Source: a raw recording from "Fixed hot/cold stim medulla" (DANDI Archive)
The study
The authors image live larval zebrafish by two-photon microscopy while the water flowing past them is warmed and cooled, to ask how neurons of the medulla (hindbrain) represent hot and cold. Optical planes were recorded one after another, each during its own run of the same temperature sequence.

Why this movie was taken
It is one plane (index 14) of fish 72, 5 days post fertilisation, nac -/-; Elavl3-H2B:GCaMP6s. The indicator sits in neuronal nuclei: each small spot is a nucleus, brighter when its neuron is active. One grey panel, 0-1068 s, 171 frames, each a 6.3 s average, so faster events are blurred; 0.893 µm pixels, 1.3 px smoothing, fixed contrast. Motion and bleaching are uncorrected; the focal plane can drift, speckle is photon noise, and the view may be rotated or mirrored. The field can include neighbouring regions. Approximate temperatures: 24.6 °C at start; cooling 33-80 s to 19.6; warming 80-107 s to 24.5, 141-167 s to 29.9 and 198-217 s to 32.3; cooling 313-408 s to 20.2; warming 498-544 s to 24.3 and 627-663 s to 31.2; cooling 737-810 s to 25.7 and 869-926 s to 19.1; warming 972-1009 s to 27.4; cooling 1024-1053 s to 25.6; then warming to 28.5 at the end.

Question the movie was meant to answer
Does the fluorescence of nuclei in this plane change with water temperature, and if so which nuclei, where and when?

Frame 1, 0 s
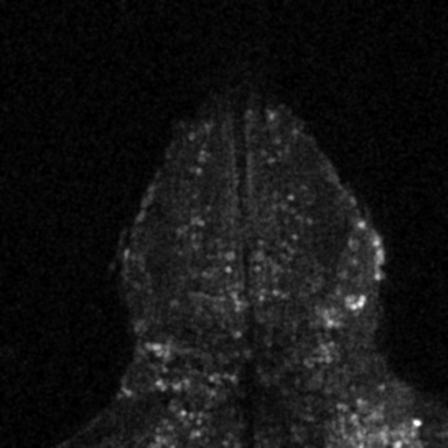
The tissue is the hindbrain of a living 5-day larval zebrafish, with neurons in columns and clusters on either side of a dark midline and darker, nucleus-poor zones farther out that are probably neuropil. The tapering end probably points toward the spinal cord and the broad end toward the cerebellum and midbrain, though the orientation is not given.

In other larval zebrafish work, trigeminal and other somatosensory neurons sense water temperature and pass it to hindbrain neurons. Some of these follow temperature level, others its change, and they feed circuits controlling swimming. When a neuron fires, calcium enters its nucleus and brightens H2B:GCaMP6s, with a rise and decay lasting seconds. The experiment will cool and warm the water repeatedly to ask which nuclei follow cold, heat or the transitions.

The fish is now at about 24.6 °C, before the first cooling. Most nuclei are dim, with scattered brighter ones beside the midline. A compact curved cluster and a string of bright cells stand out along one lateral edge, possibly ganglion or skin-associated cells, without an equally bright counterpart opposite; tilt of the plane could explain that. One frame cannot separate ongoing activity from strong indicator expression, so this is only the baseline.

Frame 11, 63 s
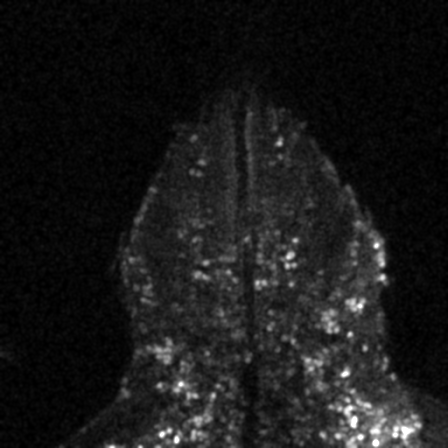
Cooling is coinciding with the recruitment of a subset of hindbrain neurons, on both sides but not uniformly. The water has been cooling since 33 s and is now probably about 21-22 °C. Nuclei toward the broad end brighten progressively from about 31 s to 63 s, the first of them close to cooling onset. By 63 s small groups flanking the midline farther toward the tapering end have also brightened, most strongly on one side.

Many neighbours stay dim, so a general gain in indicator brightness from cooling is unlikely to explain it all. The build-up suits neurons driven by falling temperature or accumulating cold, probably through somatosensory input. Spontaneous or swim-related activity is also possible, and one ramp cannot separate these.

The compact lateral cluster was already bright and changes much less, suggesting strong expression or ongoing activity. The plane shifted between 0 and 13 s, so 13-19 s is a better baseline than the first frame. During the cooling the tissue then slides steadily by about 2 µm, as if the temperature change itself moves the preparation, but the main landmarks remain recognisable.

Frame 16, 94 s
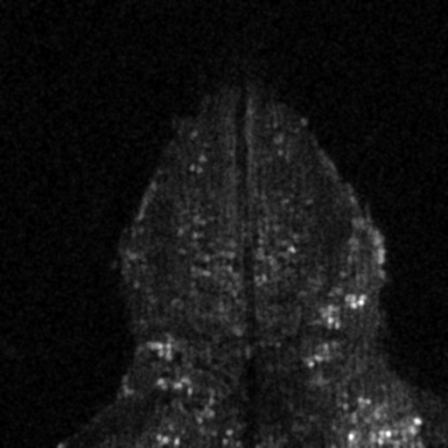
The cold-recruited population keeps building until the end of cooling, then switches off as the water rewarms. From 63 s to 75 s, more nuclei brighten on both sides of the midline, in a lateral group opposite the compact cluster and densely toward the broad end. Activity is still high at 82 s, but falls sharply by 88 s and is mostly gone at 94 s.

The water at 94 s is roughly as cold as at 63 s (about 21-22 °C), yet far fewer nuclei are bright. This favours neurons driven by falling temperature, or shut off by warming, over a simple report of cold level. Adaptation, or a bout of activity that happened to end, remains possible. Slow indicator decay would prolong the signal, so firing probably dropped even earlier.

Several compact lateral clusters stay bright, so their signal is less tied to cooling. The tissue has shifted slightly and striping appears by 94 s, so motion or focus may add to the dimming.

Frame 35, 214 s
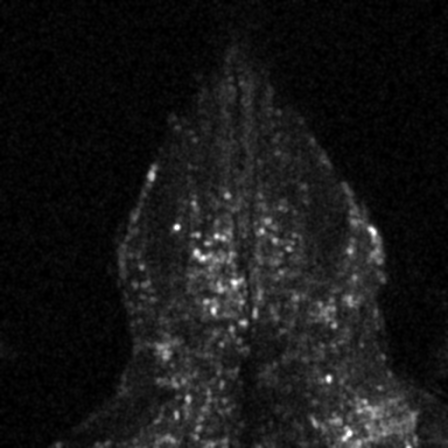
Heat near the top of the range now coincides with abrupt recruitment of hindbrain neurons. Through rewarming, the hold near 24.5 °C and the warming to about 29.9 °C, the medial columns stayed mostly dim, and they were still dim at 195-207 s. At 214 s, at roughly 32 °C, about 80 nuclei brighten within one 6 s interval, many beside the midline and much more strongly on one side, with scattered others toward the broad end.

The two earlier warmings were about as fast, near 0.2 °C per second, and larger, yet recruited few cells, so warming rate alone is a poor explanation. A high-temperature threshold fits better. So abrupt and synchronous a rise also suits a swim or arousal event evoked by heat, or a spontaneous one. In other larval work, a larger share of swim bouts are turns in warmer water (PMC8456632), which could explain the asymmetry. The tissue also changed position by 214 s, consistent with movement, and a tilted plane could exaggerate the one-sidedness.

Two lateral clusters that were bright at 94 s had dimmed by 113 s and stayed dim. The tapering end lengthened and a new midline nucleus appeared at the same time, so a focus shift is the simplest explanation rather than a fading cold signal.

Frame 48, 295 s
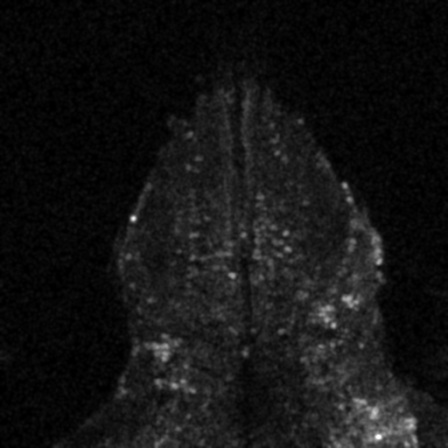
The heat-associated burst is brief: the recruited hindbrain neurons quieten although the water stays near 32-33 °C. Nuclei that rose together at 214 s have lost about two thirds of that rise by 220 s. A smaller set, mostly on the opposite side and in a nearby lateral group, brightens at 220-226 s instead, joined by one bright pair on the first side. Those fade too by about 239-251 s, leaving sparse medial activity.

This weakens the last note's high-temperature threshold as a full account, because the threshold stays exceeded while the cells go quiet. Better fits are a response to warming within the hot range, adaptation, or a heat-triggered swim bout that ended. The switch in side bias suits changing turning-related activity, but no behaviour is recorded.

The compact lateral clusters soften at 226-245 s while the plane is displaced, then sharpen again by 257-295 s. At 295 s they are no brighter than before the first cooling, so they give no sign of sustained heat signalling. From 270 to 295 s the pattern is nearly steady, suggesting a settled state in which few cells of this plane report steady heat.

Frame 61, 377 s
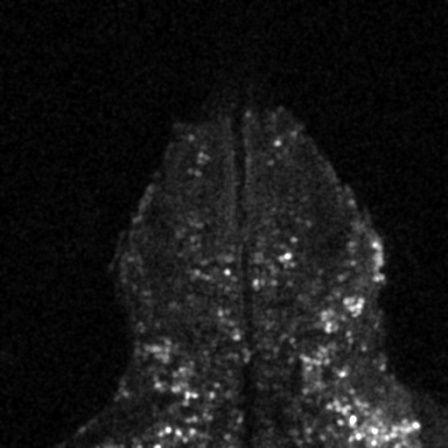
Cooling recruits hindbrain neurons again, while the water is still warm. Little changes up to 320 s, just after cooling began. By 339 s, at roughly 29 °C, nuclei toward the broad end start to brighten, and by 377 s, near 24 °C, many are bright on both sides, with a few strong ones flanking the midline.

The water has only now fallen to about the starting temperature, at which most nuclei were dim. This argues against a fixed threshold of absolute cold and favours falling temperature, the accumulated drop of about 8 °C, or adaptation to the preceding heat that makes 24 °C register as cold. The gradual build-up may reflect integration of input, staggered thresholds and slow nuclear calcium.

The paired lateral clusters on one side also brighten during cooling, while the cluster opposite changes little so far. The plane slides during the ramp, especially by 364 s near the tapering end, so some nuclei may have moved into focus, but the clusters that stay recognisable brighten too.

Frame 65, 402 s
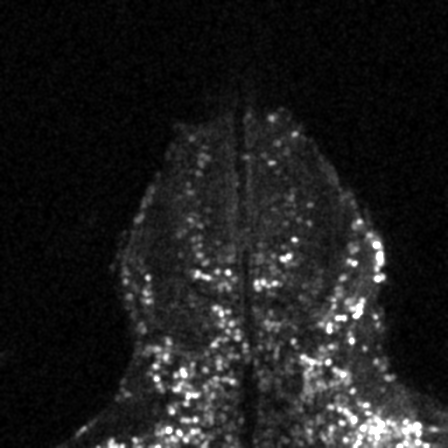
Cooling is now driving a much larger hindbrain response as the water falls from about 24 to 21 °C. Activity builds steadily, with the largest gains by 396-402 s. Groups flanking the midline strengthen on both sides, nuclei fill in densely toward the broad end, and weaker columns appear toward the tapering end. Lateral nuclei that were dim at 377 s also become distinct on both sides.

Cooling is roughly steady, so its rate alone cannot explain this late growth. Neurons probably combine falling temperature with accumulated or absolute cold, or have staggered cold thresholds, and slow nuclear calcium adds to the build-up. Arousal or swimming could also spread activity.

The bright pair near the midline seems unchanged only because it has reached the top of the display range, so it cannot be used to judge whether brightness rises uniformly. The opposite lateral cluster, which barely responded to 377 s, now brightens as well, which suggests a later threshold. Nuclei look sharper and one lateral cluster changes shape, so a small focus shift probably contributes.

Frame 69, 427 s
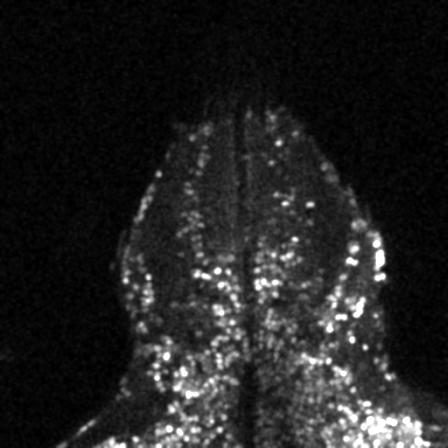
The hindbrain's cold response outlasts the fast cooling, and a second, synchronous wave then adds to it. Rapid cooling ended at about 408 s and the water has since drifted only slightly, to just below 20 °C, yet most recruited nuclei remain bright 19 s later. Through 415 s the pattern hardly changes. At 421-427 s roughly a hundred nuclei on both sides brighten within two 6 s intervals, in the medial columns, between them and the broad end, and toward the tapering end.

Slow decay of nuclear calcium could carry some signal past 408 s, but would not recruit new cells. Sustained cold input probably maintains the population. The added wave has no matching temperature step, so recurrent activity, arousal or a swim bout is its likeliest source. This weakens the 94 s note: fast cooling cannot be the whole drive, and the collapse then looks more like shut-off by warming.

The focal plane shifts a little, and edge cells appear by 427 s, so a few late additions may have moved into focus. The recognisable landmarks keep their places, however, so most of the wave is probably neural. Persistence up to 415 s does not depend on it, and adaptation may still follow.

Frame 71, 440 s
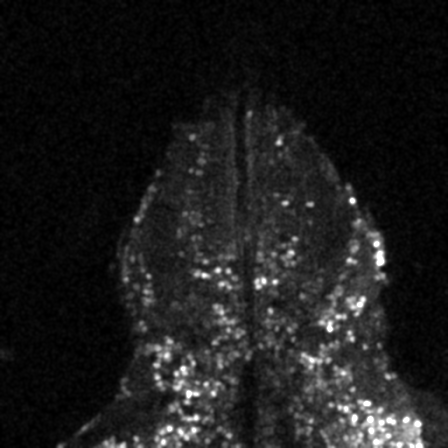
The hindbrain's cold response is now subsiding although the water stays cold and even drifts slightly lower, to about 19.6 °C, so sustained cold does not hold this whole population active. Nuclei that joined at 421-427 s lose nearly all of their gain by 440 s, as expected when a brief synchronous wave ends. The neurons recruited during cooling dim as well, more slowly, beside the midline and toward the broad end on both sides, and the column recently visible toward the tapering end largely fades. Most cold-recruited nuclei still stand above their resting brightness, including short rows flanking the midline and several lateral groups.

Adaptation of the sensory input, or the end of a burst of arousal or swimming, probably lets firing drop, and slow nuclear calcium decay smooths the fall over seconds. The surviving nuclei may signal cold level more steadily.

This weakens my claim that warming alone shut off activity at 94 s, since decline can evidently begin without it. A small focus drift also contributes: an edge cell brightens while the compact lateral clusters shrink or dim, so the true neural decline is probably smaller than it appears.

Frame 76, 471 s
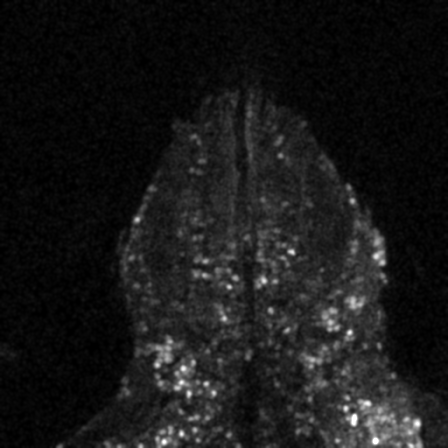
The hindbrain's cold response keeps subsiding, and gradually, although the water is still drifting colder, to about 19 °C. The fading continues through most of the interval, with clear steps by 446 s and between 452 and 465 s, when nuclei flanking the midline, toward the broad end and in the lateral groups on both sides dim. The share of cold-recruited nuclei well above rest halves, from about 80% to 40%, and by 471 s the decline has slowed. The collapse during rewarming took only about 12 s, so adaptation probably lowers the drive here, while warming may still have hastened the earlier shut-off.

A subset remains, including short rows beside the midline, and one nucleus near them becomes more prominent from 459 s. Fast cooling ended about 63 s ago, too long for leftover nuclear calcium alone, so these neurons are probably still firing, perhaps signalling cold level, unless they simply express the indicator strongly.

Focus drift inflates the decline: surface-edge cells dim abruptly by 459 s and lateral clusters blur and change shape. Selective persistence is therefore safer evidence than the overall dimming.

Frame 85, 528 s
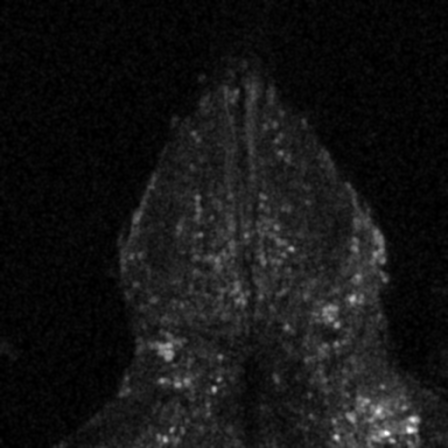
Warming appears to switch off the subset of hindbrain neurons that had stayed active through the cold hold. From 471 to 490 s, with the water near 18.5-19 °C, about 40% of the cold-recruited nuclei still stand clearly above rest, mainly the short rows flanking the midline and groups toward the broad end. At 484 s a small set of nuclei on both sides brightens abruptly and fades by 496 s, without a temperature step. Spontaneous or swim-related firing is a likely cause.

After warming begins at 498 s the decline speeds up. The lateral group toward the broad end and its weaker counterpart thin out by 503-509 s, and almost nothing is left of the midline rows by 515 s, although the water, near 20.6 °C, is still colder than at 377 s when many were bright. These neurons were probably firing tonically to cold, and rewarming removes that drive or inhibits them. This again supports shut-off by warming at 82-94 s and argues against strong expression. Continued adaptation could contribute, since some decline preceded warming.

The compact lateral clusters on both sides persist, so their signal is less tied to cold. By 528 s the plane has shifted, revealing different cells at the tapering end and losing a bright edge cell, so the dimming after 515 s is less secure.

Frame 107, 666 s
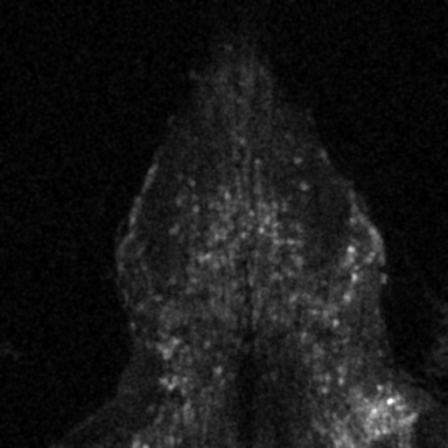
A brief, synchronous burst interrupts the rewarming, the hindbrain is then mostly quiet at mild temperature, and it may be recruited again by heat. At 534 s, as warming passes about 23 °C, some 46 nuclei brighten within one 6 s interval, almost equally on both sides. They include a transverse band crossing the midline just behind the quiet medial columns toward the broad end, small groups toward the tapering end and a row beside the broad-end midline. Most of the rise is gone by 540 s. So sudden a bilateral event suits swimming, arousal or rebound after cold better than a report of temperature. The tissue moves at the same time, which fits a swim attempt.

After warming ended near 24.3 °C at 544 s, medial nuclei are only modestly prominent at 553-590 s, when a lateral cluster is also out of its usual shape, so refocusing could explain this. They weaken by 597-641 s as the cluster recovers, and do not rise by 641 s, near 27 °C.

By 666 s, near 31 °C, many medial nuclei on both sides are brighter, as in the hot range at 214 s. Warming again evokes little below that range apart from the single burst. The 666 s image is smeared and the compact lateral clusters fade, so the plane has moved and recruitment remains tentative. Movement evoked by heat may have caused the shift.

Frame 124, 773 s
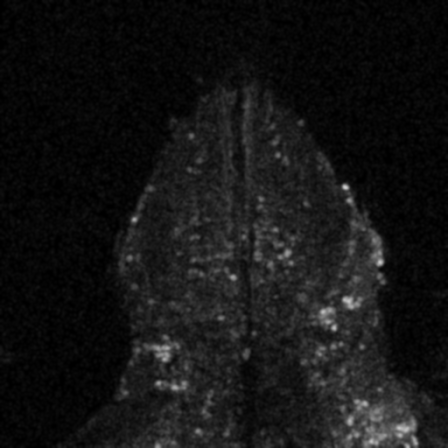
After a brief heat-associated rise, most recruited hindbrain neurons quieten while the water probably stays near 31 °C, and the cooling that follows has so far evoked little. Medial nuclei are still numerous and bright on both sides at 685 s, then thin out by 704-716 s. A few persist, mainly on one side. This resembles the transient heat response at 214-251 s and suits adaptation or a short bout of arousal. However, the compact lateral clusters return over the same frames, so the plane was shifting back; their fading at 666 s was mostly focus, and some of the extra medial nuclei probably were too.

From 716 to 735 s the pattern is steady. Cooling starts at 737 s, and medial nuclei become only slightly more prominent by 754 s without building further. By 773 s, probably near 28-29 °C, several lateral nuclei toward the broad end look brighter, possibly an early cold response. This ramp is slower than the one from 313 s, so weak recruitment is compatible with sensitivity to cooling rate, but smaller accumulated cooling could also explain it.

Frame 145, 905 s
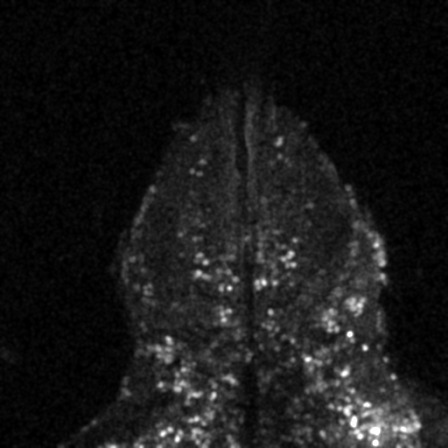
Cooling into truly cold water now drives strong recruitment of hindbrain neurons, after the previous ramp, which stayed mild, evoked only a weak response. By about 800 s roughly an eighth of the cold-responsive nuclei were brighter, beside the midline and toward the broad end. They fade almost completely by 848 s as the water drifts from 25.7 to about 24.5 °C. Cooling resumes at 869 s. Little has changed by 880 s, yet by 905 s, at roughly 21 °C, about half of them are bright on both sides of the midline, densely toward the broad end and in scattered lateral cells.

This ramp is barely faster than the weak one, about 0.09 against 0.08 °C per second, so cooling rate is a poor explanation; the colder water reached is the larger difference. A fixed cold threshold is also insufficient. Near 24 °C almost half of these nuclei were bright at 377 s, after a fall of 8 °C, but fewer than a tenth are bright at 880 s, after a fall of 1 °C. Neurons probably weigh cold level against an adapted baseline, although slow nuclear calcium delays the signal and arousal could amplify it.

The compact lateral clusters brighten little, arguing against uniform gain. They change shape slightly and the midline shifts, so refocusing may add some cells but probably not this widespread rise.

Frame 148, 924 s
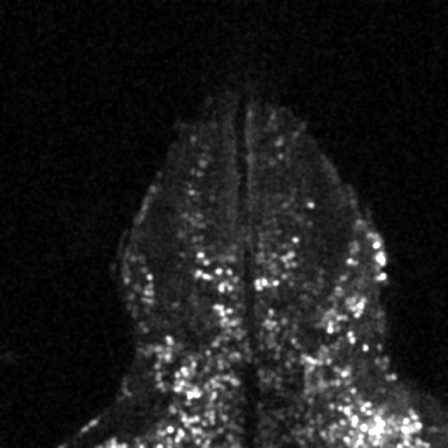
The hindbrain's cold response is still growing as the water falls from about 21 °C to just above 19 °C. Recognisable nuclei in the short rows flanking the midline keep their positions and brighten stepwise on both sides, more clearly on one. Meanwhile the population toward the broad end fills in densely. By 917-924 s a lateral group and a faint column toward the tapering end also become distinct.

The broad end leads. At 905 s about two thirds of its responsive nuclei were already well above rest, against about a third of those in the midline rows and lateral groups. The midline and lateral nuclei then rise together, and the few at the tapering end come last. Half-maximal brightness is reached within one or two 6 s intervals everywhere, so the sequence is subtle. It could reflect slightly different cold thresholds, sensory input arriving first toward the broad end, or spreading arousal or swimming, all blurred by slow nuclear calcium.

Edge cells brighten abruptly by 911 s, and the compact lateral clusters change shape by 917 s, so a focus shift makes the newly visible lateral and tapering-end nuclei less secure than the midline rise.

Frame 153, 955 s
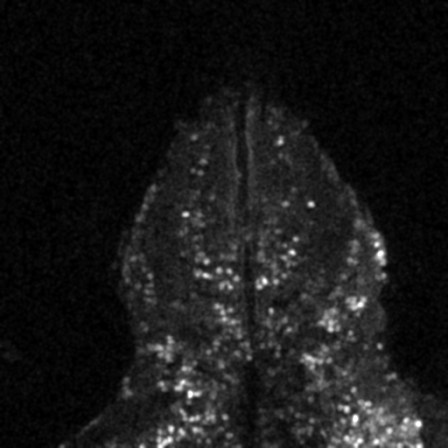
The hindbrain's cold response is adapting again, although the water has probably stayed near 19 °C since cooling ended at 926 s. Activity holds until about 930 s, then nuclei toward the broad end and in the rows flanking the midline dim progressively on both sides through 955 s. The midline rows keep their arrangement and remain visible, so a core subset is probably still firing, with slow nuclear calcium contributing less as the hold continues. The decline starts sooner after cooling than it did after 408 s, without the late recruitment seen then, which weakens any idea that cold level alone sets the response.

A nucleus at the tapering end brightens by 942 s and another in a medial column by 949 s, so the dimming is not uniform; these may be cold-hold or spontaneous signals. Several lateral nuclei that appeared late fade abruptly by 942 s as the edge cluster also changes, so refocusing probably exaggerates the loss there.

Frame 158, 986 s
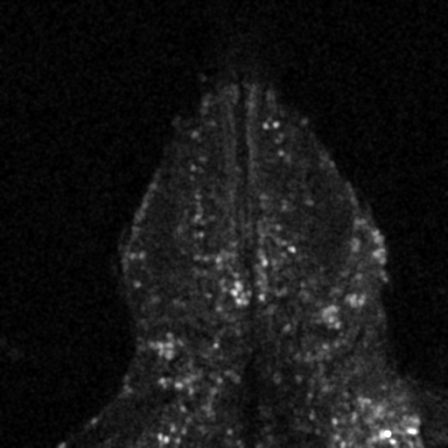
Rewarming is probably switching off what remains of the hindbrain's cold response, while a different set of neurons beside the midline becomes prominent. Nuclei toward the broad end were already dimming slowly during the cold hold. After warming starts at 972 s, they and the rows flanking the midline fade faster, on both sides. By 986 s, at roughly 22 °C, few are left, although one nucleus in a midline row stays bright. This again supports warming hastening shut-off, on top of adaptation, as at 82-94 s and 498-515 s.

Meanwhile, a compact group close to the midline and a thinner column opposite emerge by 967-974 s and are strongest at 980-986 s. These could be warming-driven or rebound neurons released from cold-related inhibition, but the first hints precede warming. Focus is also drifting: midline borders change and a new pair appears near the tapering end, so these may partly be cells entering the plane. The lateral clusters keep their shape and dim only modestly, so drift alone probably does not explain the wider fading.

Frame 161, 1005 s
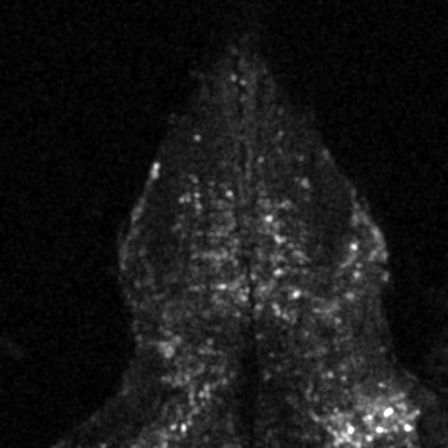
The neurons close to the midline that became prominent at 986 s quieten again while warming continues, so warming itself is unlikely to be their steady drive. By 993 s, near 23-24 °C, the compact group and the column opposite have dimmed, although the lateral clusters nearby keep their shape. This weakens the warming-driven reading in my last note; a brief rebound after cold, a short spontaneous burst, or cells drifting out of focus fits better.

By 999 s the medial tissue is mostly diffuse and dim. At 1005 s, at roughly 26-27 °C, nearly 60 nuclei on both sides of the midline brighten within one 6 s interval, more of them on one side. The event resembles the bursts at 214 and 534 s, which also came during warming and were just as synchronous. A swim attempt or arousal during fast temperature change would explain all three.

The plane changes at the same time: the tapering end lengthens, the midline borders fade, a lateral cluster breaks up and horizontal smearing suggests motion. Some of these nuclei have therefore probably moved into view, and they cannot be matched securely to earlier cells. The burst itself is plausible, but how many neurons took part is uncertain.

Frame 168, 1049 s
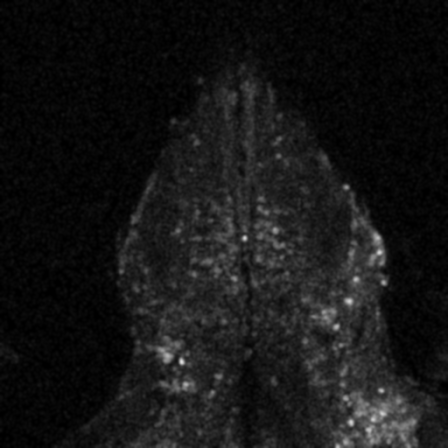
The hindbrain burst of 1005 s has mostly subsided by 1011 s, and the mild cooling that follows evokes no broad response. Warming stopped at about 1009 s. About three quarters of the burst's rise is lost in one 6 s interval, and the remainder by 1017 s. The bursts at 214 and 534 s faded as fast, so this speed suits brief warming-evoked or swim-related firing. The plane also moves: a denser, dimmer group flanks the midline, and a lateral cluster regains its compact form later, so some nuclei probably left the view.

That medial group changes little through the hold near 28 °C and the cooling from 1024 s to about 26 °C at 1049 s. As with the early part of the ramp from 737 s, a drop of about 2 °C from a warm start seems too small to recruit the cold-responsive population.

One midline nucleus brightens stepwise from 1037 s. The same nucleus was bright at 113-195 s and through much of 546-700 s, at temperatures from 24 to 31 °C, whenever the plane lay in this position, so it marks focus rather than cooling. Lateral and edge cells change between 1018 and 1030 s, and broad-end nuclei dim, but these changes are uneven and borders shift again by 1049 s, so focus may explain them.

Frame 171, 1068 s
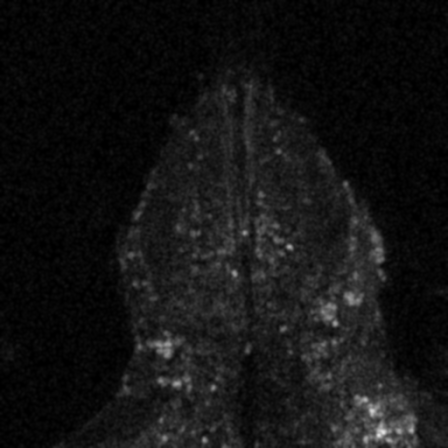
The hindbrain ends the run quiet: the final rewarming, from about 25.6 to 28.5 °C after 1053 s, recruits no broad population and no burst. The medial group on both sides of the midline thins between 1049 and 1062 s and stays sparse at 1068 s. Warming below the hot range therefore gives no steady drive here, although it has twice accompanied a brief burst, at 534 and 1005 s, and nuclear calcium may lag over so short an interval.

Single cells differ. One nucleus beside the midline brightens by 1062 s and persists, and another farther lateral stands out at 1068 s; these could be warming-related or spontaneous. The nucleus on the midline that grew at 1037-1049 s dims by 1062 s and partly returns, following the focal plane.

A lateral cluster turns from one bright spot into several cells while a bright neighbour of the opposite cluster disappears, so refocusing probably explains part of the thinning. Across the run, repeated recruitment by strong cooling, followed by adaptation and shut-off on rewarming, remains the best-supported thermal response; heat is accompanied by short bursts rather than lasting activity.

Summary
In other larval zebrafish work, somatosensory neurons pass water temperature to hindbrain circuits that control swimming. Here, strong cooling repeatedly recruits hindbrain neurons on both sides of the midline. Nuclear calcium builds up at 31-82 s, 339-427 s and 885-930 s, most densely toward the broad end and in short rows beside the midline. The water passes through similar temperatures while cooling and rewarming, but few of these neurons stay bright on the way back. They fade during cold holds (433-471 s, 930-967 s), probably by adaptation, and faster once warming begins (82-94 s, 503-515 s, 974-986 s). Cooling that stays mild (737-810 s, 1024-1053 s) evokes little. Short synchronous bursts also occur. Three came during warming: at 214 s, strongest and one-sided near 32 °C, at 534 s as a bilateral band near 23 °C, and at 1005 s. Others, at 421-427 s and 484 s, came in steady cold. They fade within seconds, so they are probably swim- or arousal-related. The cold neurons probably combine cold level, accumulated drop and recent thermal history, with slow nuclear calcium smoothing their output.

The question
Partly. For cold, yes: nuclei flanking the midline and toward the broad end brighten in all three strong coolings, to at least 1.5 times rest in about 75-90% of the cold-responsive nuclei. The 924 s frame, near 19 °C, shows this well against the quiet 829 s frame, near 25 °C, whose plane is among the most similar; 377 s shows an earlier stage. Two other planes of this fish and one plane of another fish respond to the same coolings. Compact lateral clusters change less, arguging against a uniform gain. For heat, a brief burst is supported. It comes at 214 s here and at the same point of the sequence in both other planes, and 666 s coincides with a second rise in all three. No lasting heat activity is evident in this plane. The plane moves with every temperature ramp, so single cells, especially at the tapering end, cannot be tracked securely. Single-cell tuning, swimming and arousal cannot be separated without registered traces and behaviour.

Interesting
1. Cold level and thermal history matter more than cooling rate. After a drop of about 4.7 °C, similar small fractions of nuclei brighten in two ramps from a warm start, although one was over 1.5 times faster (15% near 27 °C at 0.12 °C/s, 17% at 0.08 °C/s). In ramps ending near 20 °C, the same drop recruits 46-47%. Yet near 24 °C almost half of the cold-responsive nuclei are bright at 377 s, after an 8 °C fall, and fewer than a tenth at 880 s, after 1 °C. This could mean cold level read against an adapting baseline. Confidence is moderate, because calcium lags and focus shifts; steps of equal size from different baselines would test it.

2. The broad end leads cold recruitment slightly, midline and lateral groups rise together, and the tapering end comes last in the final ramp. This could reflect thresholds or relayed input. Confidence is low, because zones differ by only one or two intervals and the plane moves. Faster volumetric imaging would test it.

3. The 214 s heat burst is stronger on one side, and the same side is favoured at 214 s and 659 s in another plane of this fish. This could reflect a consistent turn, since a larger share of bouts are turns in warmer water (PMC8456632), or a fixed tilt. Confidence is low; simultaneous tail or motor-nerve recording, with and without paralysis, would test it.

